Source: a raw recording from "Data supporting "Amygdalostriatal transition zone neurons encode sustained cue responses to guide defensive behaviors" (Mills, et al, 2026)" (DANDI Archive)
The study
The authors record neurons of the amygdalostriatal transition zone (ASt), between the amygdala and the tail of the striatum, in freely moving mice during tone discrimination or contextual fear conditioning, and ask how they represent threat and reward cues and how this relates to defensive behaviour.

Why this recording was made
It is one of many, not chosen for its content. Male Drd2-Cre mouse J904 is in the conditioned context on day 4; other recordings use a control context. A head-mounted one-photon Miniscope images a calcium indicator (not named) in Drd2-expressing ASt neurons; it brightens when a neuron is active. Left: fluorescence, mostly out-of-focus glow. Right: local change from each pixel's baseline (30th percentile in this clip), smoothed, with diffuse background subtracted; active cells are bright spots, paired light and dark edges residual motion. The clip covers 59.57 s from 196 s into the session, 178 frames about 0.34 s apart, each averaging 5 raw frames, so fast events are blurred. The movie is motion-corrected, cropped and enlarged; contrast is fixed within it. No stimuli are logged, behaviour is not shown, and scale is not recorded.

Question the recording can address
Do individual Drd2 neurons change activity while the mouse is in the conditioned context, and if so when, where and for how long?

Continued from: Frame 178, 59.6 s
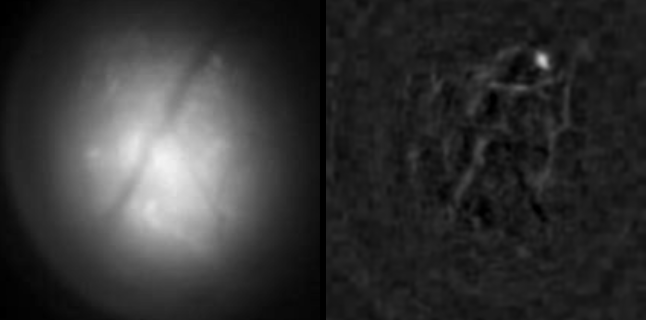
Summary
The Drd2-expressing neurons are probably GABAergic projection neurons that stay hyperpolarised until converging excitation makes them fire. Spiking lets in calcium, which brightens the indicator and then clears, halving in about 0.5 to 0.9 s in most compact cells and about 2 s in the slowest. Over this minute, activity passed among small, changing subsets of neurons, separated by near-silent spells around 14.8, 30.3 and 37.7 to 38.0 s. Many of the same sites came back. A cell beyond the vessel fired at 5.4 and 15.8 s, was intense from 24.2 to 25.6 s in two surges and again from 31.3 to 33.0 s, and fired less strongly at 56.2 s. Its close neighbour fired at 1.3, 17.5, 24, 33 and 40.0 s, the last time without it. A near-side cell burst at 7.4, 16, 32.6, 39.4 and 45.8 s. Others burst at the vessel's deep end (34.3 to 34.7 s, and again near 50.1 s), at the vessel (44.8 to 45.8 s) and on the near side, where the clearest event peaked at 49.5 s. The clip ends with one cell brightening at the end of the vessel. Tissue movement or changing blood absorption repeatedly altered the vessel signals, notably around 20, 48 to 50 and 59 s.

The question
Partly. Individual Drd2 neurons clearly change activity in the conditioned context, on both sides of the vessel, usually for about one to several seconds and often repeatedly at the same site. The compact cell at 34.7 s, bright in both views with little movement, is strong evidence; the burst at 48.8 to 49.5 s and the cell at 59.6 s also show in raw fluorescence. At 20.2 and 48.1 s, movement leaves weaker signals uncertain. Durations include slow calcium clearance, so they overestimate firing time, and a baseline taken within the clip could hide sustained activity or suppression. Clips from two other mice in the control context show the same kind of brief, repeated single-cell events, so this turnover is not peculiar to the conditioned context; whether its rate differs cannot be judged across mice with different signal scales. Without behaviour or this mouse's control session, nothing here links these events to threat or freezing.

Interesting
1. Some cells may share excitatory input, but not simply because they are close. The two neighbours beyond the vessel overlapped around 24 and 32 s, yet at 31.0 s one started about 1.5 s before the other, and at 40.0 s only the other fired. That neighbour rose within a frame of a weaker cell just deeper on four occasions (1.3, 17.5, about 21.3 and 40 s), more than time-shuffled onsets would predict. Confidence is low to moderate, since the weaker cell lies in a movement-prone place. Demixing their signals and repeating the comparison across the session would test this; two-photon imaging would check separation.

2. Bouts of activity alternated with near silence, and cell onsets tended to coincide with image shifts (correlation about 0.2 to 0.3, above chance after time-shifting). Movement or arousal may recruit these neurons, as in other striatum, or the shifts may merely add false signals. Confidence is moderate in the association, low in its cause. Aligning activity with video, accelerometry and a calcium-independent reference channel would separate these.

3. The near-side cell that peaked at 49.5 s declined smoothly and was still visible seven seconds later, whereas most compact cells faded within two to three. The elongated flank source and a far-flank source were similarly slow. They may have kept firing slowly, loaded more calcium or differ in clearance. Confidence is moderate in the difference, low in its cause. Simultaneous electrical recording and imaging, or a faster indicator, could distinguish these.

